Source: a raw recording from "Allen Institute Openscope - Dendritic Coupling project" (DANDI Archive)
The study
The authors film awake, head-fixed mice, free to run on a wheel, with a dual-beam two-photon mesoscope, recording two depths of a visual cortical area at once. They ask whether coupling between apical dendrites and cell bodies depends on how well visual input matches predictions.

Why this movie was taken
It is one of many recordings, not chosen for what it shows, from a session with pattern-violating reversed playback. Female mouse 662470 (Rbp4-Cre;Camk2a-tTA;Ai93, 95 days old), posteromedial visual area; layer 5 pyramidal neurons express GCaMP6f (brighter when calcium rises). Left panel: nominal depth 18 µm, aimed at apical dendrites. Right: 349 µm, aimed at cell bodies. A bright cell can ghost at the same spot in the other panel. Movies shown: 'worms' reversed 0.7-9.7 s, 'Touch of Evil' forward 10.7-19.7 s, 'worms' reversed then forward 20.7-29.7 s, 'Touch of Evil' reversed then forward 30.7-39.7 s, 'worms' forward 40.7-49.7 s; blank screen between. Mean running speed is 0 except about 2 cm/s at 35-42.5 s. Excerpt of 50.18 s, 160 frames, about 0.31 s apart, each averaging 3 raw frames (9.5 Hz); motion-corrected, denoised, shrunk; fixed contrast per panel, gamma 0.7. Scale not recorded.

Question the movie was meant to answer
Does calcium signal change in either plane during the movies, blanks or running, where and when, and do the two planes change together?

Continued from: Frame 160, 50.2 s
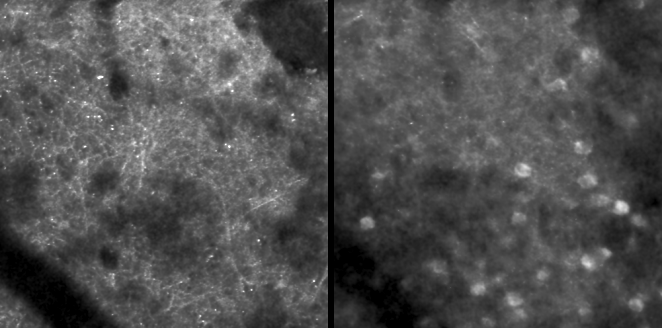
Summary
Layer 5 pyramidal neurons join two input zones: a deep soma that emits spikes and a superficial tuft that samples other inputs. In other work, backpropagating spikes or dendritic calcium spikes link them. Here GCaMP6f showed sparse firing passing from cell to cell. Somata flared singly or in short sequences (1.6-1.9, 7.6-8.2, 13.3-13.9, 19.3 s) and usually recovered within about a second. The tuft mesh mostly stayed steady apart from brief flashes, the broadest early one at 1.6-1.9 s. Both planes were most active in the third clip: branches lit at 22.4-23.0 and 23.7-24.0 s, then a thick forked branch at 25.6-25.9 s as two somata burst. Single somata later fired strongly at 28.4, 30.0, 33.1 and 35.0 s. One fired at least twice, at 37.2 and 38.8 s, and stayed raised past 42 s, largely during running. Another burst at 44.8 s, at rest, and a lower-edge tuft branch active at 27.1-27.5 s lit again at 46.7 s. Activity was low at the end.

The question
The movie answers partly. Calcium clearly changes in both planes: in scattered deep somata throughout, and in restricted tuft branches, mainly at 22.4-27.5 s, with shorter events at 1.6-1.9 and 46.7 s. Changes occur during clips and also in blanks (a dendritic segment at 10.1 s, a soma at 30.0 s that was already rising before offset). There was no sustained population-wide response to movie onset, offset or running (35-42.5 s); a slow focus drift began well before running and did not step with it. The planes do tend to change together: the area active in each rose and fell in step (rank correlation 0.57, or 0.43 after removing ghost overlap and whole-field brightness; at most 0.21 and 0.18 when one plane was shifted in time), most strongly at 20-31 s and weakly afterwards. The best matches were at 1.6-1.9, 22.4, 22.7-23.0, 23.7-24.0 and 25.2 s. Yet strong somatic bursts at 28.4, 33.1, 35.0 and 44.8 s lacked visible tuft partners. In V1, nearly all tuft transients were paired with somatic ones, while about 40% of somatic ones faded before the tuft [PMC6974354]; unpartnered bursts here may also have had tufts outside this thin plane. Shared input could align different cells. Because no trunk was traced and each sequence ran once, the movie cannot show whether reversal alters coupling.

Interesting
First, one lower-edge tuft branch and a second process near it lit together at 27.1-27.5 and again at 46.7 s, during forward or probably forward "worms". A different, thick forked branch filled along its length at 25.6-25.9 s. The repeat suggests one neuron prone to dendritic calcium spikes or backpropagating bursts, perhaps driven by the same movie. I am confident of the branch identity, less of its cause. Tracing it to its soma and repeating the clip would test this.

Second, a triangular neuron, nearly invisible at rest, saturated at 28.4 s and again at 35.0 s, losing most of its calcium within about a second. It may have low resting calcium, low expression or strong burst firing. I am fairly sure it is one cell. Cell-attached recording and an expression marker would separate these.

Third, neighbouring somata fired independently. In one close pair, one cell burst at 25.9 s and the other at 30.0 s, each while its partner barely changed; in another pair only one burst at 44.8 s. Neighbours may receive different inputs or differ in excitability. I am fairly sure of the difference, not its cause. Repeated movies and paired recordings would test it.

